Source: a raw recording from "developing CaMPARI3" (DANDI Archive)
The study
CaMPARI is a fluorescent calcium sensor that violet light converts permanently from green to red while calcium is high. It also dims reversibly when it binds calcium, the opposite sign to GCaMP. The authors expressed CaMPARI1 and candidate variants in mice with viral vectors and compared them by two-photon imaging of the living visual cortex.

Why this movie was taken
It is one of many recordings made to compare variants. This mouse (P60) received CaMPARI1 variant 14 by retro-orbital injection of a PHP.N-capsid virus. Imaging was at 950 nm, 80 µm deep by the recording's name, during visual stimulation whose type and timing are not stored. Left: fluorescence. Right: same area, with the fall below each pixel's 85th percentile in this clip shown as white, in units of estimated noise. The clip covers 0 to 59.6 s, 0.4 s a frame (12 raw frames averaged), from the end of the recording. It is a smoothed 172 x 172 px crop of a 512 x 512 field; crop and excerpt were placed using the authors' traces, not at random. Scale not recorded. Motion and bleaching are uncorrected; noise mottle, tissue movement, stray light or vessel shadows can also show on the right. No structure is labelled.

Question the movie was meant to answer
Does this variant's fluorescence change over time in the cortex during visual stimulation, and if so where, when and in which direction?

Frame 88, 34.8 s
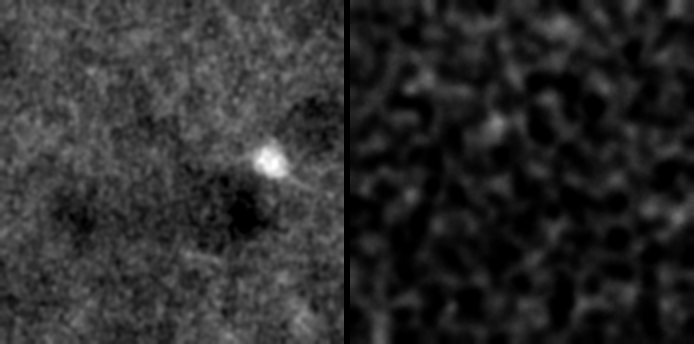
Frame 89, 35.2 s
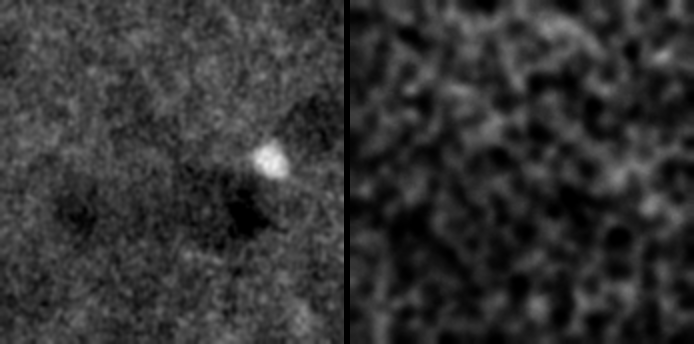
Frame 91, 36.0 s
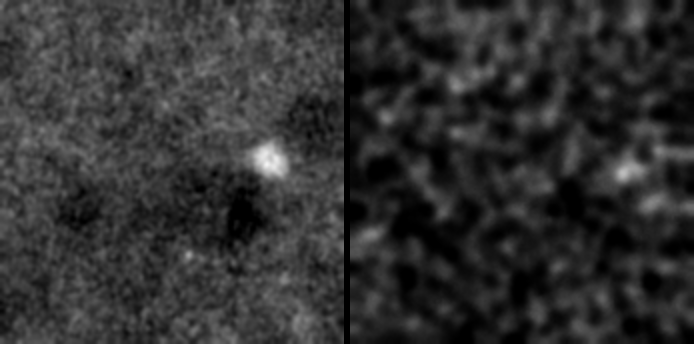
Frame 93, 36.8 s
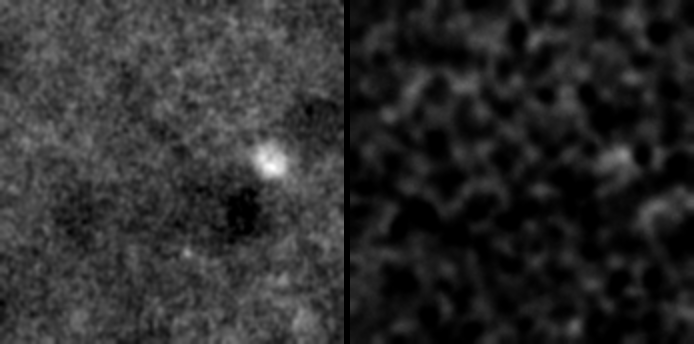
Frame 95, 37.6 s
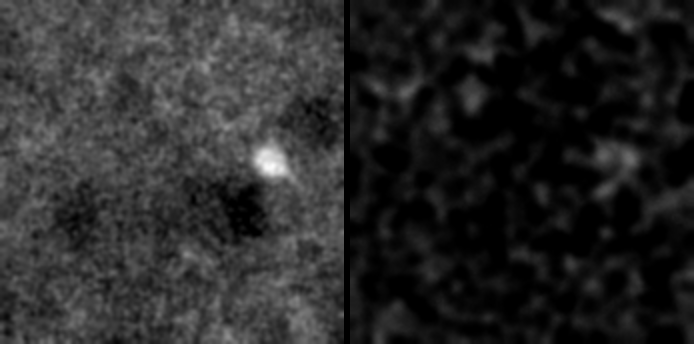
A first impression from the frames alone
The bright body stays dim for about six seconds after the neuropil has begun to recover. Seen: body and neuropil start to fall together at 34.8 s. The neuropil turns at 35.6 s, but the body stays 6 to 8% low to 41.2 s and recovers only by about 45 s. By 40.8 to 41.2 s the loss fills the body's footprint while the surrounding haze has nearly gone. Established: purified CaMPARI1 releases calcium with a half-time near 2.4 s, so a plateau this long needs continuing entry, slow clearance or a non-calcium cause. Inference: repeated firing, a long dendritic plateau, or a slow glial calcium event if the body is not a neuron. The patch was chosen to include a local dip, so finding one is not itself surprising.

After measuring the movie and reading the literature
One cell stays dim longer than its surroundings
In mouse visual cortex, one bright cell body dimmed together with its surroundings but stayed dim about six seconds longer, which probably means its calcium stayed raised for several seconds, though this was seen only once and its cause was not tested.

The tests that would settle the cause (an inert fluorophore, a depth stack, the stimulus log, a cell marker) cannot be run on these files. What follows concerns one event in one body.

CaMPARI dims when it binds calcium. At 34-35.6 s the cropped field loses about 5% of its brightness and a bright body, probably a cell body, loses 8%. The surroundings recover most of this within two to three seconds. The body stays 6-8% low until 41.2 s, steps up at 42 s and is nearly back by 45 s. The first reader's description is accurate. The body-minus-surround dip keeps a half-height width of about 8 s in 11 of 12 background choices; outside it the longest comparable stretch is 2.8 s. The loss fills the body's outline, and none of 102 discs elsewhere behaves alike.

Focus is the main worry. Texture match and contrast drop slightly in the event and one small spot dims by the same fraction as the body. But a blur large enough to explain the body would more than halve the small spots and brighten the rim; the spots lose 7-15% and the rim darkens. Blur only approximates an axial shift, and a second focus test had no power. Focus remains possible but unlikely.

The kinetic argument mostly holds. Purified CaMPARI1 releases calcium at 0.29 per s; release alone would leave 0.04 of dimming at 41.2 s, and 0.17 remains. A drive-plus-release model needs about 7 s of raised calcium. Four variant 14 bodies in other movies recover with time constants of 0.4 to 2.7 s. This body's own decay is too noisy to exclude slow clearance. The dendritic-plateau and glial readings have no support beyond compatibility.

The plateau did not repeat: 0 of 5 other bodies, in four movies, show a clean one of 8 s. Their largest dips are 2.4-6.0 s wide, so dimming lasting seconds is ordinary here.

Averaging and smoothing cannot create the plateau: they stretch a brief pulse to 1.2 s. The single plane leaves axial motion open, and the crop and excerpt were chosen for the clearest dip, so its frequency cannot be judged.

No source paper was found. The nearest paper opened, PMC9871923, describes CaMPARI1 dimming in V1 during 4 s gratings, with example traces by its Figure 4A caption. New here is only one variant 14 trace. Whether it outlasts a stimulus is unknown, because stimulus timing could not be recovered.

Conclusion: a real, single, several-second dimming of one body, most simply sustained firing; an ordinary case of a known kind.

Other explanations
1. Small focus change or tissue movement, about 14%. For: texture match is lowest at the dip (0.847, mean 0.874); far-field contrast falls in the plateau and correlates with body contrast outside the event (r 0.54); one small spot lost 15%, the same fraction as the body; dark patches lost 9 and 14% of contrast. Against: a blur that cuts the body by about 16% would take two small spots to 0.47 and 0.42 and far contrast to 0.67 (observed 0.85, 0.93, 0.91) and brighten the rim by about 10 units (observed -5.9). Blur only stands in for an axial shift. A second test, predicting the body from far-field texture components, failed as a test: cross-validated R2 was negative, so it excludes nothing.
2. Slow calcium clearance or slow sensor release in this cell, about 7%. Release alone fails by published kinetics and by the other variant 14 bodies; slow clearance is not excluded.
3. Glial calcium event, about 5%. Untested. The size (about 10 um if the lab's 300 um field applies) and one short process do not decide it.
4. Vessel, haemodynamic or light change, about 3%. May add to the field-wide dip; does not explain a body-limited plateau.
5. Processing, under 1%. Subtraction is not needed, and a 0.4 s pulse becomes only 1.2 s wide after the stated smoothing.

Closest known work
Nearest: PMC9871923 (opened, passages read). Same: CaMPARI1 used as a dimming sensor in mouse V1 at 950 nm, 30 frames/s; 4 s gratings with 4 or 8 s of gray; median peak response -0.105. Differs: parent sensor, local injection, response measured only within the 4 s stimulus; passages read give no dimming duration. Left as new: the single-trial time course of one variant 14 body, one event.
PMC6202339 (opened, passages read). Same: kinetics of the parent sensor, release 0.29 per s, slow kinetics named as a drawback. Differs: purified protein, culture and slices in the passages read.
PMC11630621 (opened, passages read). Same: layer 2/3 cells firing for seconds. Differs: muscarinic plateau potentials, prefrontal slices, electrophysiology. A possible mechanism only.
PMC10570384 (opened, passages read): mentions CaMPARI's dynamic recording; no comparable trace in the passages read.

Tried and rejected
- Recovering the stimulus timing: 9640 frames at 30 per s is 321 s, matching 40 trials of 8 s in the related protocol, and the first field dips come about 8 s apart (1.6, 9.6, 16.8, 25.2 s). The later ones (35.6, 47.6, 58 s) do not, and 8 s phases disagree across the six movies, so no stimulus clock was recovered.
- Lateral movement as the cause: shifts under 0.4 px.
- Neuropil subtraction as the cause: the dip stays with coefficient 0.
- Defocus modelled as blur: does not reproduce the pattern.
- Focus proxy from texture components: no predictive power, discarded.
- Single-exponential fit from 36 s: uninformative, tau 13 +/- 17 s.
- Faint process beside the body as a focus landmark: too noisy.
- Two scripts stopped on errors and were redone.
- Corrected from my first draft: the largest-event widths in other bodies run to 6.0 s, not 5.2 s.

